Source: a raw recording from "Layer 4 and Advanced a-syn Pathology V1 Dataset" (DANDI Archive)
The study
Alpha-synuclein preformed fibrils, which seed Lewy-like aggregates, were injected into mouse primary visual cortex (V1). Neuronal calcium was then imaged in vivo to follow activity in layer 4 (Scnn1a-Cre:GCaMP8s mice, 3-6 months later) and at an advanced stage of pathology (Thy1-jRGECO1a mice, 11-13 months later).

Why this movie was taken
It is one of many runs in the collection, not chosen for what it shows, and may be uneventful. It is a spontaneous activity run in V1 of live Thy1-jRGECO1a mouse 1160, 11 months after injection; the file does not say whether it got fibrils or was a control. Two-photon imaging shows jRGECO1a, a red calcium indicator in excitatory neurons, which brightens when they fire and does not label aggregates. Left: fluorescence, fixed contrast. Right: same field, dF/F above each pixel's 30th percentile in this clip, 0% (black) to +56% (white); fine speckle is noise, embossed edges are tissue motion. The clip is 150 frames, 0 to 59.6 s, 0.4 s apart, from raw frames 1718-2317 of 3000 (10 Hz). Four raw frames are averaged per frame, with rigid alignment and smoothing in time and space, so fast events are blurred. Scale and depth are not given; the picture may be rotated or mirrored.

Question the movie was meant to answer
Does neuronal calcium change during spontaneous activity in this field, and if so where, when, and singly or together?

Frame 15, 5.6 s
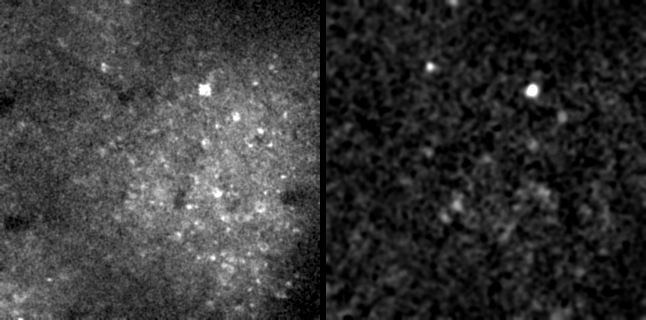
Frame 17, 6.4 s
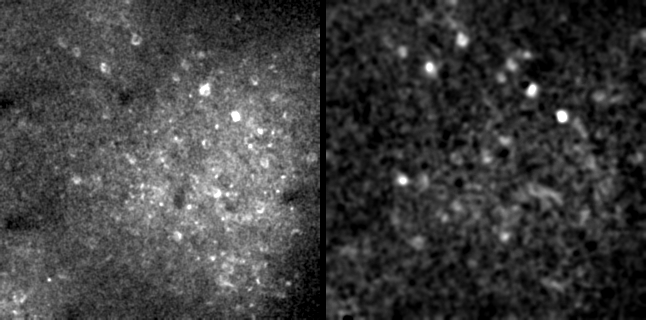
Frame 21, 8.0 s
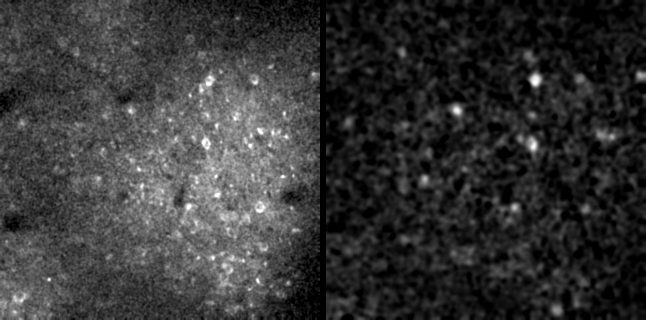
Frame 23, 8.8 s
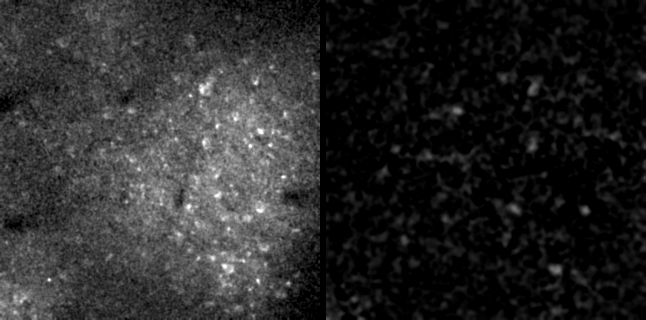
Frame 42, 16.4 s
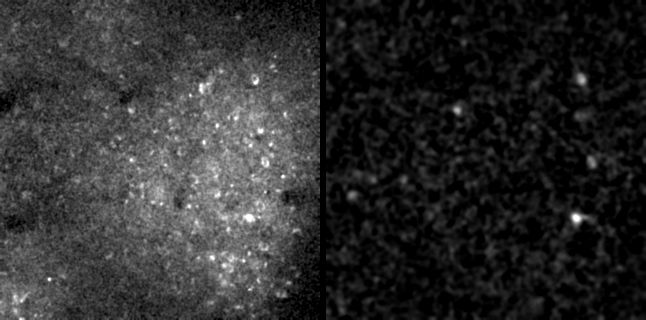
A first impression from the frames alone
Neurons in the sparse region seem to fire almost only in the strong shared episodes, while dense-patch neurons also fire between them. Seen: the distant upper soma is bright at 5.6-6.8 s and again at 24.8-25.6 s. The far-side soma is bright at 6.4-6.8 s and again in the same place at 23.6 s. The soma near the upper edge is bright at 6.4-6.8 s and again at 40.8 s. A fourth appears only near 6.4-6.8 s. These times match the strongest neuropil rises (near 6.4, 24.0 and 40.8 s). In the sheets these cells are otherwise mostly dark, while dense-patch somata take turns through the clip. Known: cortical neurons differ in how strongly they follow population activity ('choristers' and 'soloists'). Inference: the two zones may differ in population coupling. Each episode recruits a different subset, so the choristers would not form one fixed group. The simpler alternative is that dim labelling hides weaker events in the sparse zone.

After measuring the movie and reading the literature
Sparse-zone neurons also fire outside shared bursts
In one minute of mouse visual cortex imaging, the dim-zone neurons did light up at the moments reported, but more than half of that zone's detected flashes (18 of 32) fell outside the three strong shared episodes, and a smaller difference from the bright, crowded zone could not be settled.

Against the claim first: of 32 clear transients in 20 active sparse-zone ROIs, 18 fall outside the three strong episodes the reader named. The reader's proposed test over all 3000 raw frames could not be run, and nothing here tests cause.

The named bright moments are real. The upper soma brightens at 6.0 and 25.2 s, the far-side soma at 6.4 and 23.6 s, the soma near the upper edge at 6.8 and 40.8 s, all at least 13 noise units above baseline after subtraction of their own surround, as compact or ring-shaped cells. The last two do fire only then. The upper soma, however, also fires at 12.8, 17.6 and 29.6 s, and other sparse cells fire between episodes, for example at 10.8, 12.0, 15.6 and 46.8 s.

The two zones overlap widely. Events inside the windows are 14/32 sparse and 24/65 dense (p 0.27). True exclusivity of 90% would have been detected with power of at least 0.94; a milder 70% could be missed at the highest threshold. Planted 0.3 dF/F events were recovered alike in both zones, but 0.2 events were often missed.

A weaker difference stays open. Coupling to neuropil is 0.19 sparse and 0.11 dense (p 0.12). The largest sparse events favour neuropil peaks (11/13 vs 19/33, p 0.042 uncorrected). Matching for peak and noise, the test the reader asked for, gave p 0.064 in one match but a median of 0.13 over 500 matches; adding baseline brightness to a regression gave 0.34. The lean weakens without the first episode (p 0.48), disappears with a smaller neuropil coefficient and with brightness-only zones for events, and reaches significance in 0 of 4 other movies; three reverse it for large events, while one from the same mouse leans the reader's way.

The likeliest explanation, an inference at about 75%, is selection: the 6.4 s episode recruited 8/20 sparse and 10/43 dense ROIs, and dense cells active in it behave alike later. Tissue movement near 6 s may add a little. Frame averaging and a 20% excerpt can hide weak events and give one episode undue weight, but cannot create the off-episode events.

Diverse population coupling in mouse visual cortex is known (nearest opened paper PMC7224697). What would be new is a link to labelling zone, which is not established here. The record names no such analysis and no source paper was found. Fibril status is unknown, so no link with pathology can be drawn.

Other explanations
Contributors can overlap, so these do not sum to 1.
(1) Real but modest higher coupling of this sparse zone, about 15%: for, the lean in every main-movie coupling median and the matched tests; against, CI spans zero, weak without the first episode, 0.33 vs 0.33 at neuropil coefficient 0.7, no event difference with zones cut by brightness alone (18/47 vs 17/47 and 20/59 vs 24/65), 0/4 other movies.
(2) Dim labelling hides weak events, about 25% as a contributor: for, 0.2 dF/F transients recovered 14/60 sparse vs 24/60 dense; against, equal at 0.3, and event rates match (1.60 vs 1.51 per ROI).
(3) Axial movement near 6 s, about 15% as a contributor: for, image match falls from about 0.84 to 0.77, static-puncta contrast falls to 0.84 and 0.86 at frame 15 and the puncta pattern changes, a punctum beside the upper soma vanishes in frames 17-18; against, contrast is back to 0.94-1.00 in frames 17-18 when most sparse cells are bright, cells light at different times, and over the clip the focus index does not follow neuropil (r 0.04).
(4) Neuropil bleed-through, under 5% for the named cells: local spots after surround subtraction.

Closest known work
Nearest opened: PMC7224697 (opened, passages): broad population coupling among mouse visual cortex neurons by two-photon imaging, citing Okun 2015. Same: measure, area, method. Differs: about plasticity of tuning; no labelling zones. Left as new: only an unproven zone lean.
PMC13171287 (opened, passages): macaque V1/V4 soloists and choristers, cells can switch by condition. Differs: species, electrophysiology, no zones.
PMC5519560 (opened, passages): V1 neuropil fluctuations coherent over at least 200 um; here left-dense neuropil r 0.98. Differs: visual responses, healthy mice.
PMC8643497 (opened, passages): striatal fibril seeding raises spontaneous activity and whisking-associated correlation in S1. Differs: area, injection site, no zones.
PMC6181368 (opened, passages): Thy1-jRGECO1a lines differ in labelling density and evenness. Differs: no population-coupling result seen.
PMC7318612 (abstract only): axial motion artefacts. PMC8376248 (abstract only): partly stable V1 ensembles.

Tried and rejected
Not possible here: the reader's own test over all 3000 raw frames, and any test of cause. Run and not decisive: zone-specific neuropil (p 0.11, 0.22), leave-one-out soma coupling (0.19 vs 0.09, p 0.32), partialling out focus (0.21 vs 0.12, p 0.13), four surround coefficients, dropping the first episode, brightness-only zones (p 0.09-0.22), matching and regression. Went against me: a circular time shift of the mean-coupling difference gave p near 0, and event-fraction time shifts reached 0.013-0.04 for large events; these treat cells as fixed, and the cell-level tests do not agree. The planted test on correlation had power about 0.08, so the correlation result cannot reject a difference. ROIs were found by activity, so silent cells are not sampled; 18 ROIs lie outside both zones.
Processing: averaging 4 raw frames, temporal smoothing and resizing blunt brief weak events in both zones and could hide some between episodes; that would exaggerate exclusivity, not create the events found outside the windows. Rigid alignment does not correct axial motion. The clip is 600 of 3000 raw frames (20%), so one strong episode carries much weight, and the zone lean could be produced by this excerpt.

